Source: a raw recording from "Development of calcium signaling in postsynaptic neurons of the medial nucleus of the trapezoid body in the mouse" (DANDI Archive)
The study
The authors image calcium in neurons of the MNTB, an auditory brainstem relay driven by the calyx of Held, in slices from mice aged one day to three weeks (hearing onset about day 12), while giving transmitter receptor agonists or trains of electrical stimuli.

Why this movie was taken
It is one of many recordings made to compare calcium signalling through different receptors across ages; it was not selected for what it shows. The slice is from a female mouse, postnatal day 21; DHPG, an agonist of group I metabotropic glutamate receptors, is applied at a time and dose not stored in the file. Widefield GCaMP fluorescence brightens as calcium rises. Left: fluorescence at fixed contrast, not bleach-corrected. Right: dF/F against each pixel's first 40 s, with a rough linear regional bleaching correction, smoothed, background not subtracted; black -5.2%, dark grey no change, white +15.7%. One in two raw frames is shown, about 6 s apart, 0 to 595.1 s; pixels binned 4x4. Scale not recorded; orientation may be rotated or mirrored. Motion is uncorrected: on the right, paired light and dark edges suggest movement, slow cell darkening may be bleaching, and bands or uniform shifts may be optical.

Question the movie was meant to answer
Does fluorescence in MNTB cells change during a recording with DHPG at this age, and if so when, where and in which direction?

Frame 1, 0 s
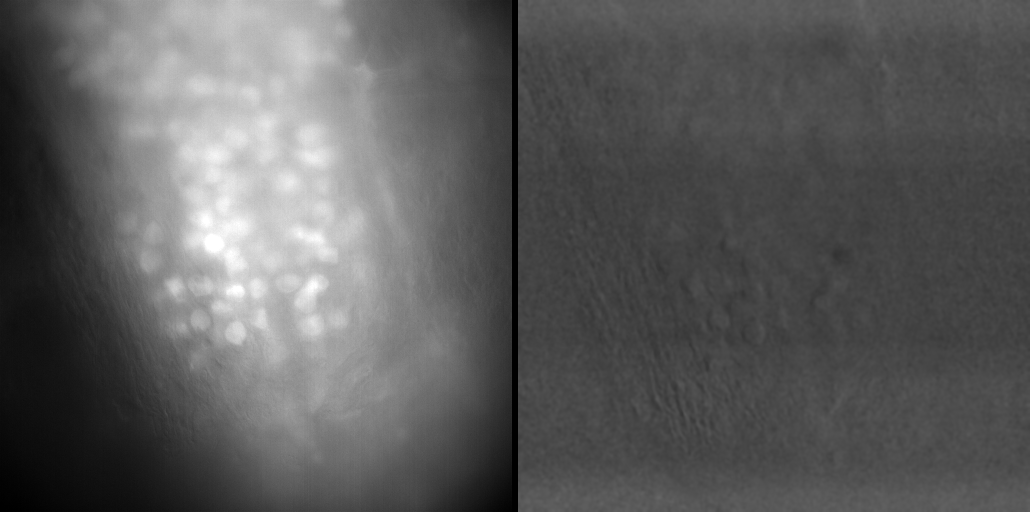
The medial nucleus of the trapezoid body (MNTB) is at rest here, its principal neurons forming a cluster of rounded GCaMP-filled somata bordered by fibre-like tissue. From other work, each principal neuron is driven by one calyx of Held, a giant terminal that releases glutamate mainly onto fast AMPA receptors; the neuron relays that timing as glycinergic inhibition to neighbouring auditory nuclei. At P21, over a week after hearing onset, this relay is nearly mature, and strong calcium buffering and extrusion probably keep resting calcium low.

DHPG activates mGluR1 and mGluR5 without needing nerve impulses. Both occur on MNTB neurons, and mGluR5 also on the calyx, where it enhances spontaneous glutamate release; group I agonists also depolarise MNTB neurons and promote their firing, an effect that persists into adulthood (PMC7674593). Somatic calcium could therefore rise by Gq, phospholipase C and store release, or by entry during extra firing. The recording tests whether either is strong enough to show in the somata.

No soma stands out as active against the baseline. The brightest cells in raw fluorescence need not hold the most calcium, since GCaMP expression and depth also differ, and the haze over one end of the nucleus probably comes from out-of-focus cells. Faint paired edges on somata and fibres fit slight tissue movement rather than signalling.

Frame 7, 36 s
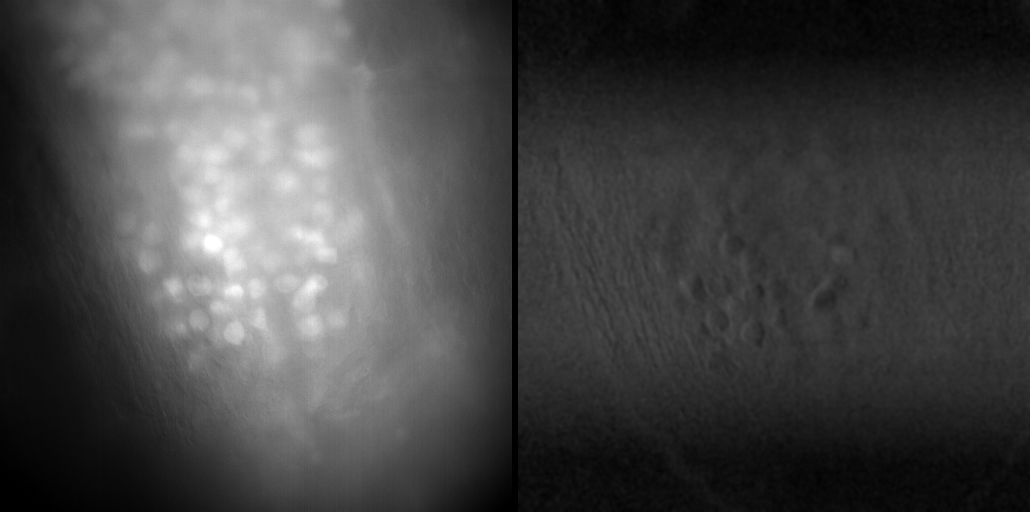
The principal neurons stay essentially at rest through these first 36 s, with no soma or group of somata showing a calcium rise that stands clear of the background. The broad dark bands cross somata, fibres and dim tissue alike and come and go within 6 s, so they are optical rather than falling calcium.

The slice is creeping slightly: by 36 s somata and the neighbouring fibre-like tissue have shifted together by about a twentieth of a soma's width, which puts stronger light edges on one side and dark edges on the other. One soma on the flank opposite the brightest cell goes from slightly darker than its surroundings at 0 s to slightly lighter at 36 s, a change of about 1.3%. It remains when the shift is allowed for, so movement alone does not explain it; slower bleaching than its surroundings or a very small calcium rise are both possible.

Either DHPG has not yet reached the cells, or they have not responded to it measurably. This interval also lies within the reference period, so a slow rise here would be partly hidden.

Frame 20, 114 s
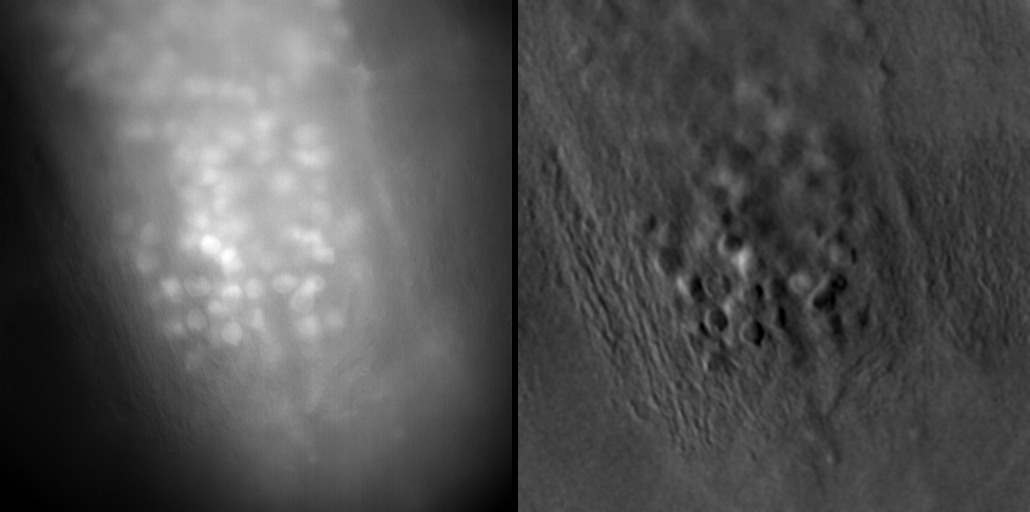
Several principal neurons now probably raise somatic calcium, one after another rather than together. A soma at the nucleus's edge brightens by 48 s to nearly 2% above its surroundings and has lost about half of that by 114 s. Another, at the border of the hazy end, rises from about 66 s and peaks by 84 s. Two more follow at 72 to 84 s and hold at about 2.4%: one between the brightest cell and the hazy end, one in the sharply focused part of the nucleus. The strongest, beside the brightest soma, starts at about 96 s and reaches nearly 5% by 114 s, also visible in raw fluorescence. A blurred soma within the hazy end joins it at about 102 s.

The slice has crept by about a seventh of a soma's width, but these rises fill whole somata and persist when that shift is allowed for, while focus is still steady. Whole-soma rises lasting tens of seconds fit slow Gq-driven store release or calcium entry better than single synaptic events. Staggered onsets could reflect uneven drug arrival or receptor density, but without the application time, spontaneous activity remains just as possible.

Most neurons show no rise, and some darken slightly, as expected from bleaching.

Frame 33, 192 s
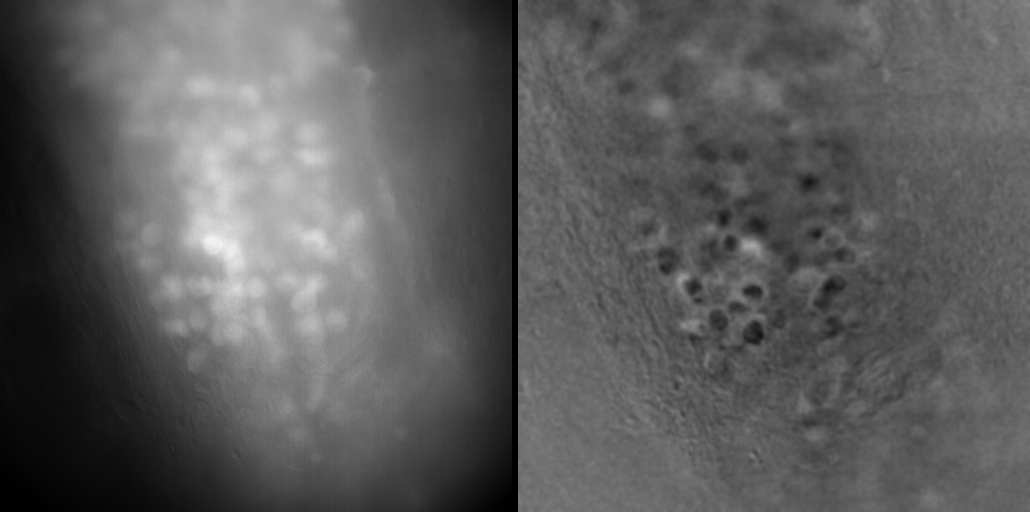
The MNTB still gives only scattered, cell-by-cell responses, with no collective rise. The strongest soma, beside the brightest one, peaks about 5% above its surroundings near 120 s even as the slice slides back, then loses half of that by about 165 s and most of it by 192 s. The sharply focused responder holds near 2% to about 156 s before declining, and the earlier cells at the edge and hazy border fade. A new soma at the far margin of the hazy end rises from about 120 s, peaks near 132 s and is gone by 180 s, a separate slow transient.

From about 156 s many somata become dark centres with light rims while the raw image softens. This probably reflects focus drift added to bleaching, not falling calcium, and it must also exaggerate the responders' apparent recovery. Pale soma-sized patches that grow at the hazy end and nucleus edge from about 160 s are therefore ambiguous.

Cell-poor tissue lightens slowly along with the nucleus towards 192 s, so that part is not neuronal. Most neurons show no resolvable rise, so any DHPG response looks sparse at this age, though the application time remains unknown.

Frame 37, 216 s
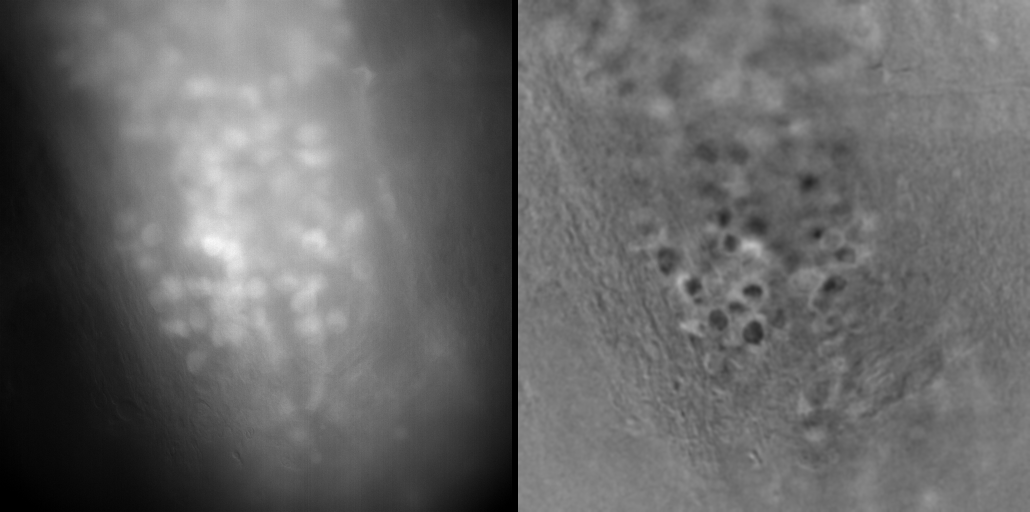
The MNTB changes little over these 24 s, and there is still no collective response. The strongest earlier responder, beside the brightest soma, has now fallen back to its starting level against its surroundings. The compact light patch still visible there lies between the two somata rather than over the responder, and it grew as the image defocused, so it is better read as spread light than as a calcium plateau. Unresponsive neighbours have lost 3 to 4% over the same period, however, so defocus could be masking some remaining signal in that soma.

One blurred soma at the border of the hazy end gains about 1.4% on its surroundings by 216 s while its neighbours do not, a possible slow calcium rise, though its blur makes this weak. The older pale patches at the hazy end persist without much growth and remain ambiguous.

The dark-centred, light-rimmed neurons keep the same pattern, as expected from a held focal offset plus bleaching. Somata and tissue outside the nucleus lighten together, so I would not call that a calcium rise.

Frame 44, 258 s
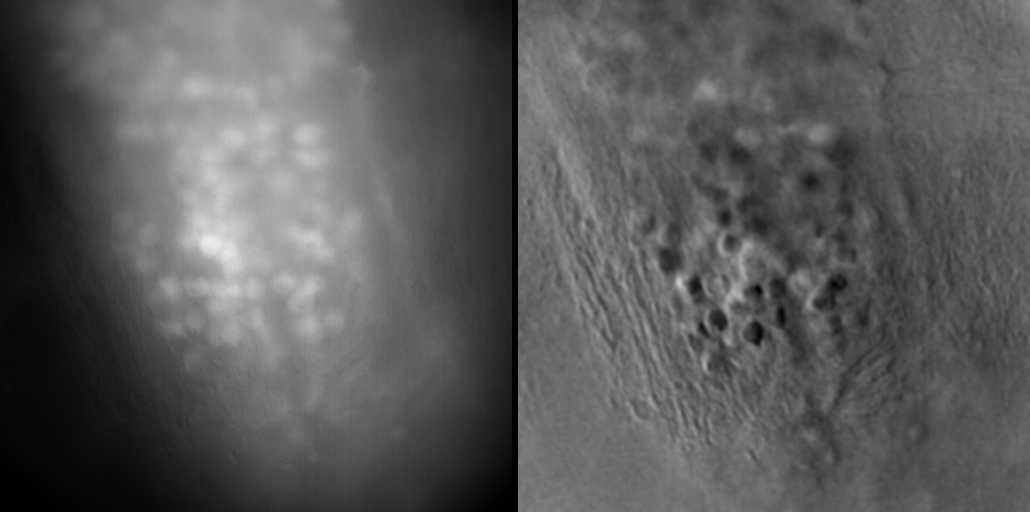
The MNTB still shows no collective calcium rise, but one neuron at the border of the hazy end is now a good candidate. It is level with its surroundings at 216 s, brightens as a whole body from about 222 s and is about 2% up by 246 to 258 s. The climb starts while the slice is almost back at its starting position and before focus recovers, so movement or refocusing alone explains it poorly; slow mGluR-driven or spontaneous calcium entry or release is possible. A blurred neighbour stays raised. Another patch deeper in the haze peaks near 240 s and then weakens, while an older one at the nucleus's edge fades.

Beside the brightest soma the pale patch thins into an arc around a greyer centre, as expected if it was spread light between cells rather than a filled soma.

From about 246 s, edges sharpen along fibres and somata as the slice slides again, by about a seventh of a soma's width. The slow lightening shared by the nucleus and cell-poor tissue peaks near 234 s and is fading by 258 s. That swing follows no cell type, so it is optical or a bath effect, not a shared calcium rise and fall.

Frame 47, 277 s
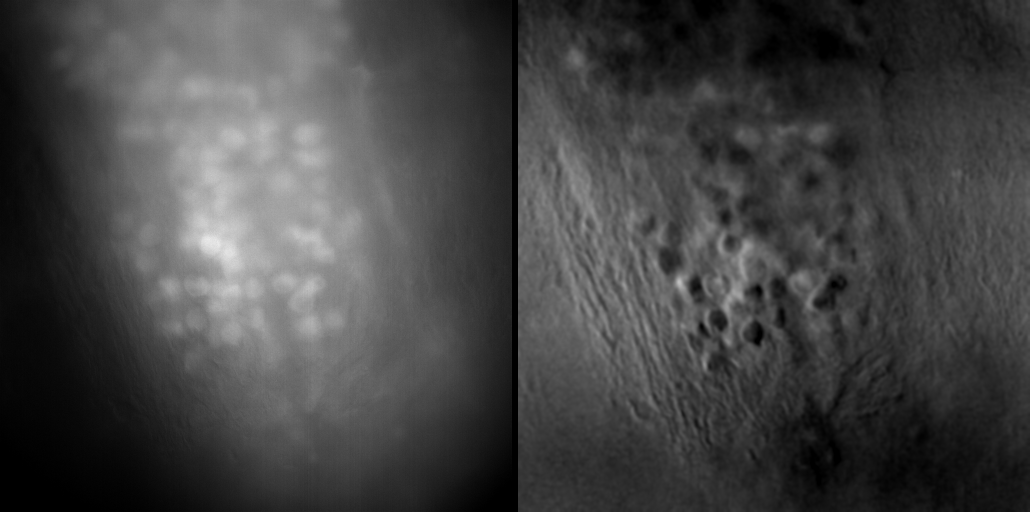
The MNTB still shows no collective calcium rise, but single neurons at the hazy end may be changing independently. At its outer edge, a blurred soma-sized patch climbs from about 258 s and is nearly 3% above its own surroundings by 277 s, even as the tissue around it darkens. The steady climb in one soma-sized spot fits a slow calcium rise, spontaneous or mGluR-driven, though the blur leaves its source uncertain. The compact patch deeper in the haze weakens by 270 s, so if it was calcium, extrusion and store reuptake are probably now winning.

The border soma and its paler neighbour stay raised, perhaps slightly less, and the pale arc near the brightest soma persists. Dark-centred neurons keep their pattern, with no sign of new signalling.

The broad darkening at both ends by 277 s spans cells, fibres and dim tissue without following the nucleus, so it is optical, not falling calcium.

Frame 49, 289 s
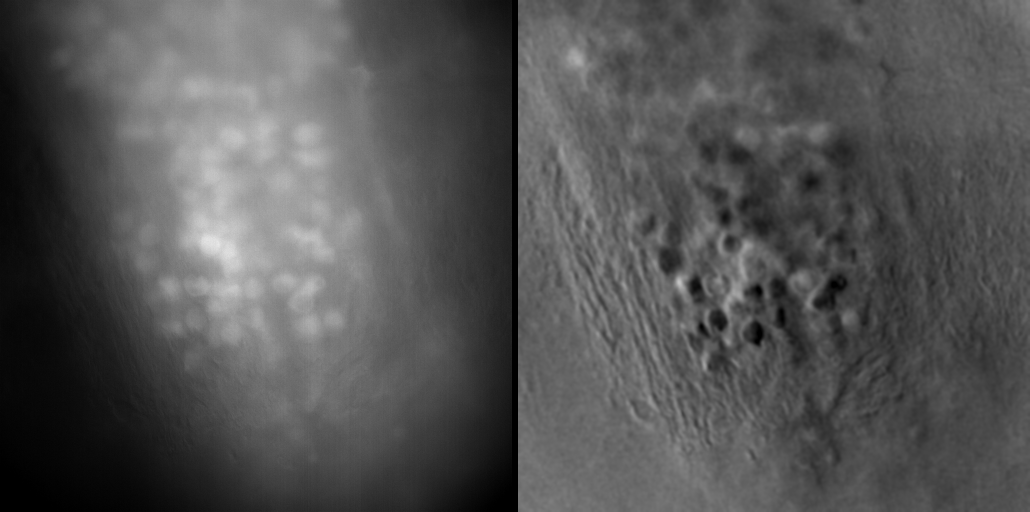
One principal neuron at the nucleus's edge, just beyond a pair of dark somata on the side opposite the brightest cell, now probably raises its calcium. Its soma blended into its surroundings at 277 s, lightens faintly by 283 s and is a compact pale disc by 289 s. The whole cell body brightens without a matching dark edge, while its neighbours and the nearby fibres keep their pattern, so movement or refocusing explains it poorly. A climb over about 12 s fits store release or calcium entry downstream of mGluRs, but spontaneous firing could do the same in a single cell.

The outer patch at the hazy end also stays pale through 289 s, which strengthens the case for a slow rise in that neuron, though its blur leaves the source uncertain. The other candidates hold roughly steady, and most neurons show no new response. The darkening at both ends lifts across cells and surrounding tissue alike, so it is not a calcium recovery.

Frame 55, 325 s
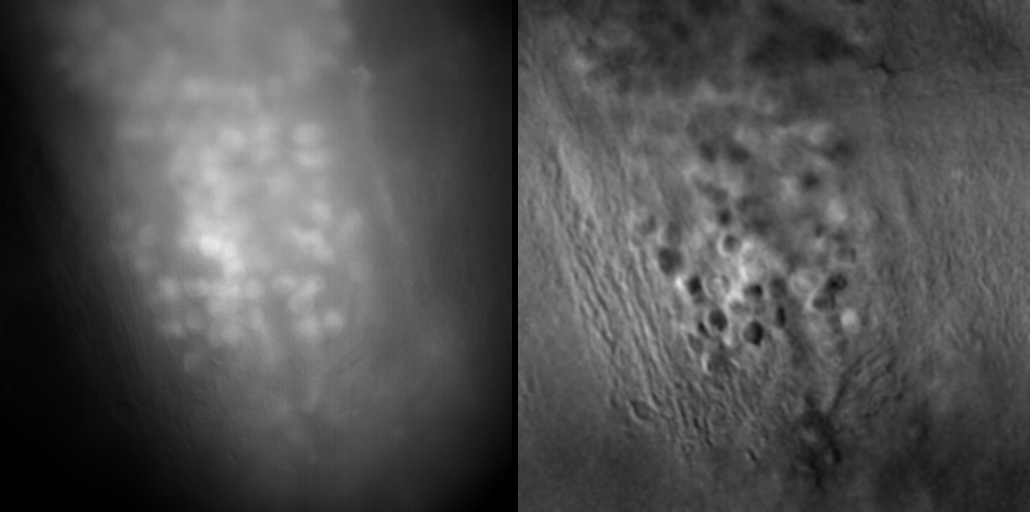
Two principal neurons on the side of the nucleus opposite the brightest cell now probably hold raised calcium. The edge soma noted at 289 s keeps its whole-body brightening and strengthens, from about 2% to just over 3% above its surroundings by 325 s, making it one of the more convincing responders. A second soma along the same flank, closer to the hazy end, begins to lighten by 301 s, is distinct by 313 s at about 2.5% and is still raised at 325 s. Neither has a matching dark edge, the slice holds its position over this interval, and the dark somata nearby keep their pattern, so movement is an unlikely cause.

Each soma does most of its climb within about 25 s and then flattens, which suggests calcium release or entry that comes to balance extrusion. Their onsets, roughly 15 to 20 s apart, again suggest cell-by-cell activation, either mGluR-driven or spontaneous.

The outer patch at the hazy end has lost about half of its contrast with its immediate surroundings by 325 s, as a recovering cell would, though its blur still hides the source. The pale area beside the brightest soma strengthens at 325 s, but surrounding tissue lightens too, so it is not a clear new response.

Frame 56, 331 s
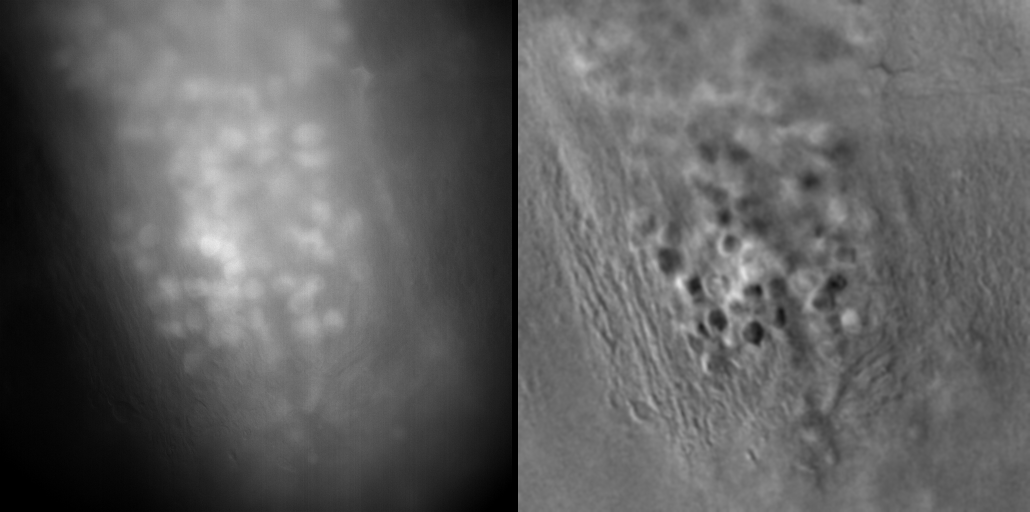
The MNTB's signalling is essentially unchanged over these 6 s: no new soma raises its calcium convincingly, and there is still no collective response. The edge soma beyond the dark pair keeps its compact, whole-body brightening while the shading around it changes, which supports a sustained calcium elevation in that neuron, now lasting about 40 s. Entry or store release is probably still balancing extrusion there, although the trigger, DHPG or spontaneous activity, remains unknown. The second soma along the same flank is still raised but stands out slightly less, too small a difference to call recovery.

The darkness at both ends of the field lifts across cells, fibres and dim tissue together, while the middle of the nucleus does not change, so it is optical rather than a calcium rise. Blurred pale patches at the hazy end look brighter in consequence. Against its immediate surroundings, though, the outer patch is no stronger than at 325 s, so its earlier fading still fits recovery. The dark-centred neurons keep their pattern, with no sign of signalling.

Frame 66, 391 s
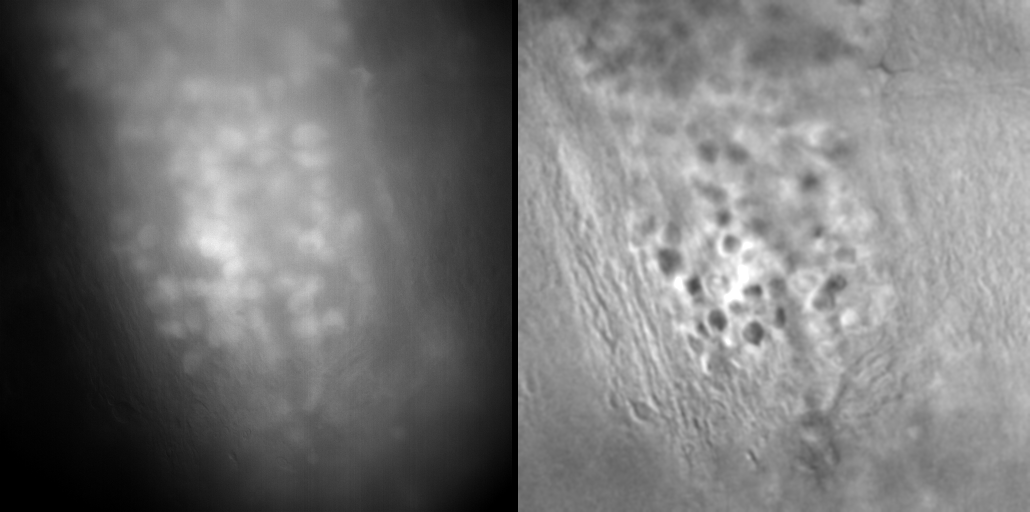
The edge soma beyond the dark pair is probably starting to recover from its calcium rise. Its pale disc peaks at about 3.5% above its surroundings at 337 to 343 s, then declines from 361 s to just under 2% at 391 s, an early slow decline after roughly a minute, as expected if extrusion and store reuptake now outpace entry or release.

The second flank soma recovers sooner. Its compact rise, at its height around 319 s, is down to about 1% by 361 s, leaving a broader mottled area around it that no longer follows one cell body.

Beside the edge soma, just outside the cell bodies, a faint, uneven patch wider than a single soma emerges from about 350 s, reaches a little over 1% by 373 s and persists to 391 s. Its slow growth and lobed outline could fit calcium rising in dendrites or, if they express GCaMP, an astrocyte responding through mGluR5. Blur from a deeper cell or a focus change could look similar.

The lightening at 391 s comes in a single 6 s step and is as large outside the nucleus as within it, so it is optical, not a collective response. Dark-centred neurons keep their pattern.

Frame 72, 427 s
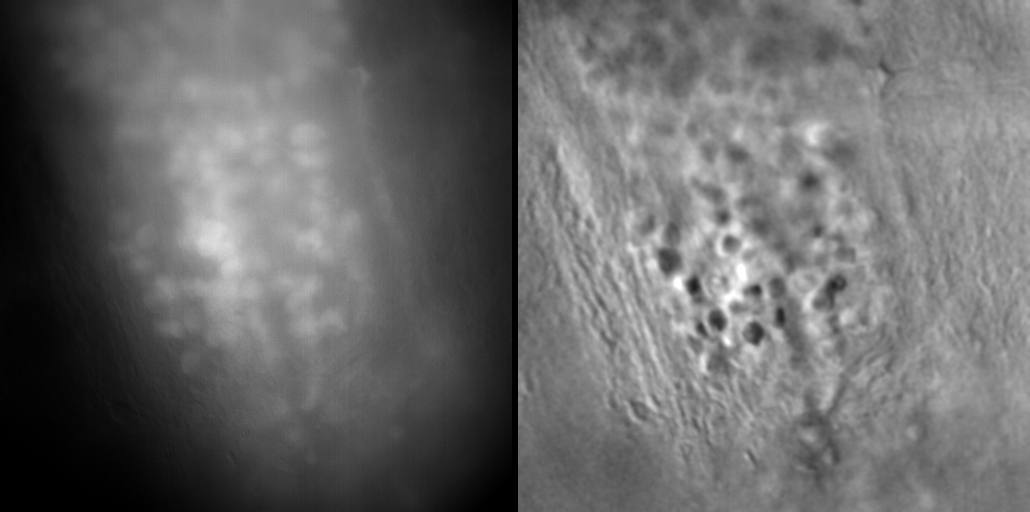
The edge soma beyond the dark pair continues its slow recovery. Its pale disc still stands out at 403 s and weakens to about 1% above its surroundings by 427 s, a third of its peak, so the neuron is not fully back to baseline more than two minutes after its rise began. Extrusion and store reuptake are probably winning, whatever raised the calcium. The wider lobed patch beside it fades only slightly, so the two need not share a source, and a change of focus could dim both.

The soma near the border of the hazy end, on the same flank, looks much brighter from about 391 s and is a compact bright spot by 427 s. It is the cell that brightened there earlier, and most of the gain is movement: the slice slides further over this interval, to about a quarter of a soma's width, a dark patch lies directly against the bright one, and fibre edges sharpen in step. Allowing for the slide, the soma gains only about 0.3%, too little to call a calcium rise.

The darkening by 427 s includes tissue outside the nucleus and is optical. There is still no collective response.

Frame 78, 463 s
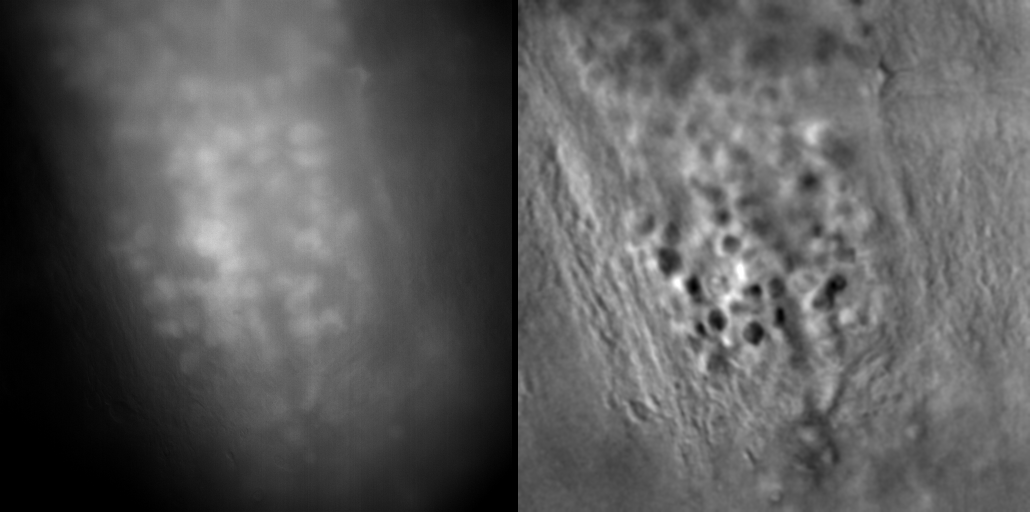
The MNTB shows no new convincing calcium response between 427 and 463 s, and still no collective rise. The bright spot near the border of the hazy end persists with a dark patch pressed against it, and that patch deepens by 463 s as the slice slides on to about a third of a soma's width. Allowing for the slide, the soma there is within about half a percent of its surroundings and falling slightly, so displacement explains the pair better than a calcium plateau.

On the flank beyond the dark pair, the edge soma's compact pale disc remains visible at every time point, 1 to 1.5% above its surroundings, and does not decline further. A low residual calcium elevation is possible, but lasting focal offset could leave the same trace.

The dark-centred neurons keep their pattern, probably focal offset plus bleaching. Cells, fibres and tissue outside the nucleus lighten together around 445 s at both ends of the field and darken by 457 to 463 s, so that swing is optical. Nothing here ties any candidate to DHPG.

